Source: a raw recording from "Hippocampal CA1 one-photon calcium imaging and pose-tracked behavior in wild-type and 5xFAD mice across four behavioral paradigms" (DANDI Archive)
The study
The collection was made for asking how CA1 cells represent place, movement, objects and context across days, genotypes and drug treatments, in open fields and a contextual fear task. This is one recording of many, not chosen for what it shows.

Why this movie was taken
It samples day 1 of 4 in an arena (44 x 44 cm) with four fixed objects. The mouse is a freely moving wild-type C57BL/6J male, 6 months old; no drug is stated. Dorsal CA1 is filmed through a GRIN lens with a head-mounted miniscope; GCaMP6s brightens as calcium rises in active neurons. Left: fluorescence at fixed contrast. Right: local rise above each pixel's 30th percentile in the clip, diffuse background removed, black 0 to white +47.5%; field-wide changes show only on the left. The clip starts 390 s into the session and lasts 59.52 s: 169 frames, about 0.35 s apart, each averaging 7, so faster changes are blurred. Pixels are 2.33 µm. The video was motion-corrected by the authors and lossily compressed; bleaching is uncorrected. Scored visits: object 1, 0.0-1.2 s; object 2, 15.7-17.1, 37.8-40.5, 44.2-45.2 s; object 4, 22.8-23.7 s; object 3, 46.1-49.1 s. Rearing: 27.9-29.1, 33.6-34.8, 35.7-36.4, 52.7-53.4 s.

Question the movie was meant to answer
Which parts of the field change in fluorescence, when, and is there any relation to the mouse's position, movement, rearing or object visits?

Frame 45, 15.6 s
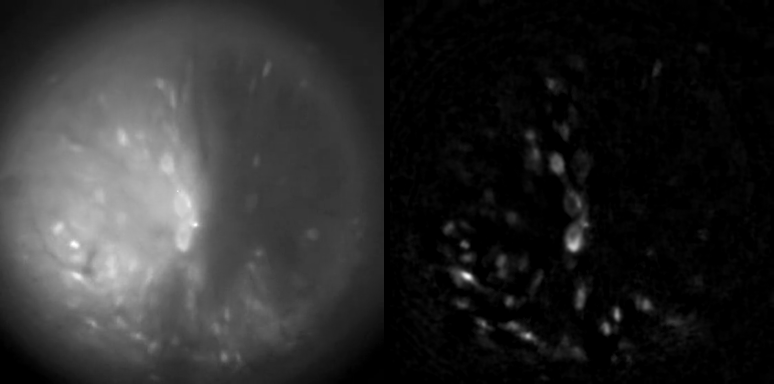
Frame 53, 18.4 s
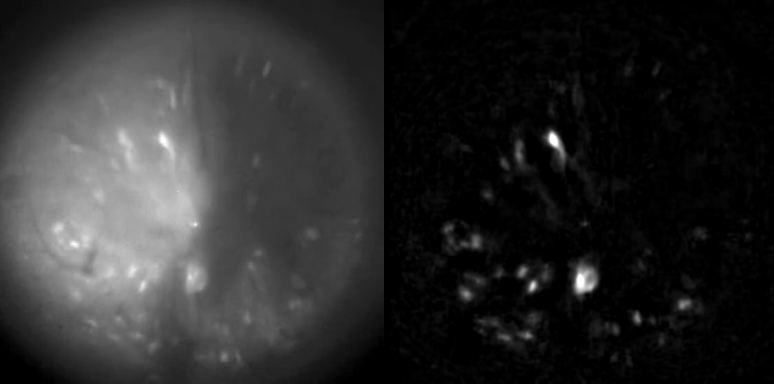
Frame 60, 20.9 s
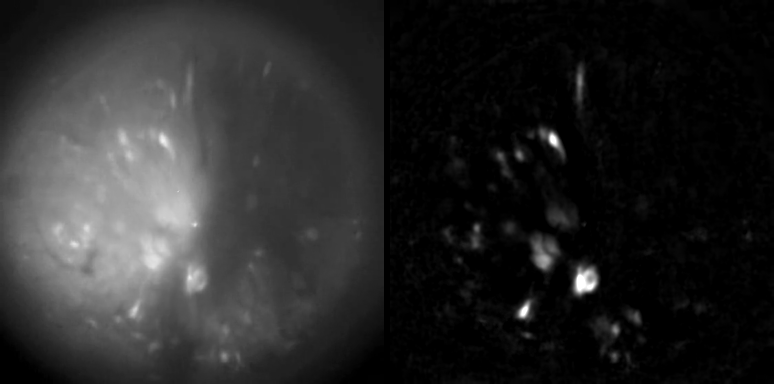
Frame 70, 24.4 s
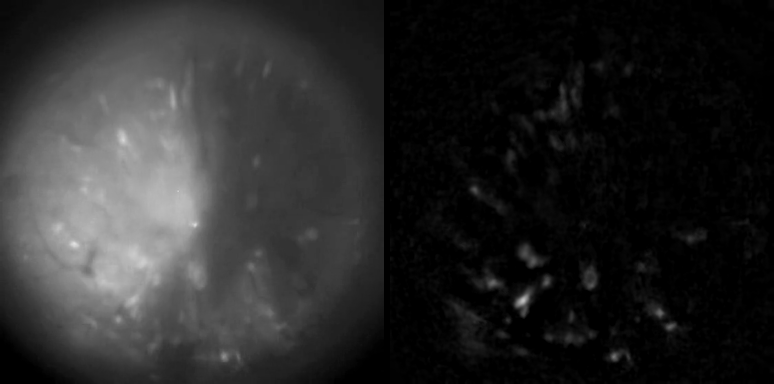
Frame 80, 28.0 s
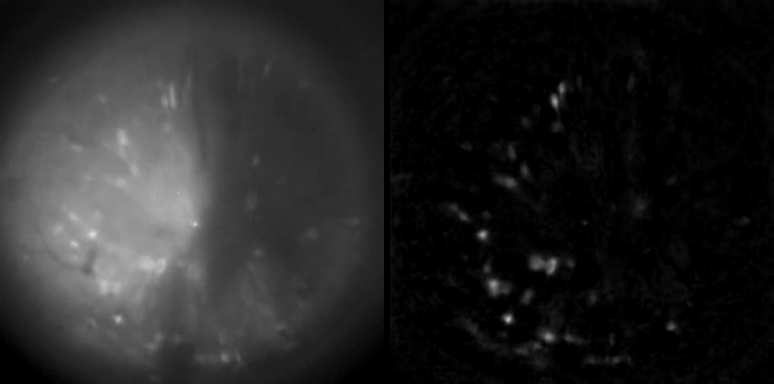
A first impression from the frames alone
The same cells fire in the same order on two wall-side passes by object 2, about 30 s apart. Seen: a large margin body (12.8 s, 43.2 s), then a bright-tissue body near the end of contact (17.0 s, 45.0 s), then the ring with its adjoining core (18.4 s, 45.7 s). The close-ups at 18.4, 20.9 and 46.1 s show nearly the same ring-core shape at the same site. The second run is compressed, as was the mouse's pass. The centre-zone object 2 visit (37.8-40.5 s) lacked the strong margin burst. Known: CA1 place cells fire in order along a route. Inference: a route-locked sequence may already be present on the first day with these objects. The core reappears alone after object 3 (49.2 s), so its members are not exclusive to this route.

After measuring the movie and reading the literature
Brain activity by one object repeats, faster
When one mouse came back to the same object by the wall half a minute later and passed it faster, much of the imaged hippocampus went through a similar series of activity patterns in the same order about twice as fast, although one of the cells first picked out as repeating turned out to be a different cell.

Limits first: the series was seen in one pair of passes in one mouse, the one comparable pair (mouse H36) did not show it, and position track, heading and head pitch were not available.

Cells of hippocampal CA1 fire at particular places, so a mouse repeating a route should show the same series of active cells, faster if it moves faster. The first reader thought three sites showed this on two wall-side passes by object 2.

One of the three is mistaken. The large body at the bright-dim margin is a wide ring on the first pass and a smaller body about 10 µm away on the second. Frames agree within a pass (0.87 and above) but not between passes (0.34-0.66), while neighbouring cells and fixed tissue stayed in register. The second-pass body also fires around the first pass, but there it comes last. These are most likely two overlapping neurons, a known difficulty in one-photon video. The bright-tissue cell does precede the ring-core pair by about a second on both passes, but it also does so on day 2 without a scored object visit, so it does not prove a route.

The broader idea fares better than its examples. The whole active pattern at 11.9-15.7 s resembles 43.1-45.3 s more than other far-apart epochs resemble each other. The match runs forward: 11.9-19.0 s onto 43.1-46.3 s, reached by 0.02% of far window pairs with the named cells removed, in all four sub-regions, and with the best order of 120 rearrangements; only 2% of the best unrelated pairs do that. It survives my own filtering of the left panel, so the display's processing did not produce it; frame averaging cannot match events 30 s apart. Compression is about 2.2, against 2.6 for the wall stays. Other wall epochs and the centre-side object 2 visit do not match, and focus was similar.

Against it: the windows were chosen after viewing, order is weak after the mouse leaves the wall, the number of shared extracted cells was near chance, and onset-order tests on those cells were inconsistent. What is seen is the repeat; that position or route causes it is inferred, and posture or a repeated action remains a rival.

Rapid CA1 place fields are established: about a quarter appear at the first visit in freely exploring mice, and 30% on the first lap in virtual reality. The dataset record, as far as it was shown, reports no such sequence, and I found no source paper. This is an ordinary case of known place coding, with one cell misidentified.

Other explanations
1) Behaviour- or posture-locked firing at wall approach, object contact and exit rather than position: about 22%. For: both passes share these acts. Against: other wall epochs do not match. Not separable without tracking and head pitch. 2) Focus, image shift or processing: about 3%. Against: static shift at most 0.25 px; focus index 3.48 and 3.63, clip mean 3.51, SD 0.47; result survives an independent bandpass of the left panel. 3) Chance or choice of windows: about 5% for the whole-field match (0.02% of far pairs reach it, but n = 1 pair); likely for the named triplet, whose first member is two cells. 4) M1 and M2 one cell seen differently (separate question): about 10%. For: 0.94 after a 3-4 px shift and NMF merging. Against: both shapes occur within the first pass period, neighbours match at zero shift. 5) B then RC as a local motif not tied to object 2 (separate question): 3 of 5 RC onsets over two days follow B within 1.5 s, post hoc p 0.003, one without an object; 2 of 5 do not.

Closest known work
PMC8775446 (opened), nearest: unrewarded free exploration, miniscope CA1, same vector type (AAV-DJ-CAG); 25% of place fields present at first visit, mean tuning latency 247 s on day 1. Same: place-specific CA1 firing repeating within the first session. Differs: circular track, many laps, tracked position. Left as new: only a single example beside one object in an open arena. PMC8137926 (opened): 30% instant CA1 fields in new virtual environments; head-fixed, two-photon. PMC5871355 (opened): CNMF-E, demixing overlapping cells in microendoscopic video, relevant to M1/M2. PMC5321734 (not opened; abstract): landmark-tied CA1 place cells on a cued treadmill.

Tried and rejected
Single-component NMF merged the two margin cells; event-image correlations and shift tests separated them. Onset-rank correlation of extracted cells was inconsistent; it takes one steepest rise per cell in a coarse window and its injected control was idealised, so I weigh the whole-pattern alignment more, but the disagreement stands. Image shift, focus, the display's baseline processing and generic wall activity were tested and rejected. Seven-frame averaging blurs events below about 0.35 s but cannot create a match 30 s apart; clip excerpting limits the test to one pair of passes.

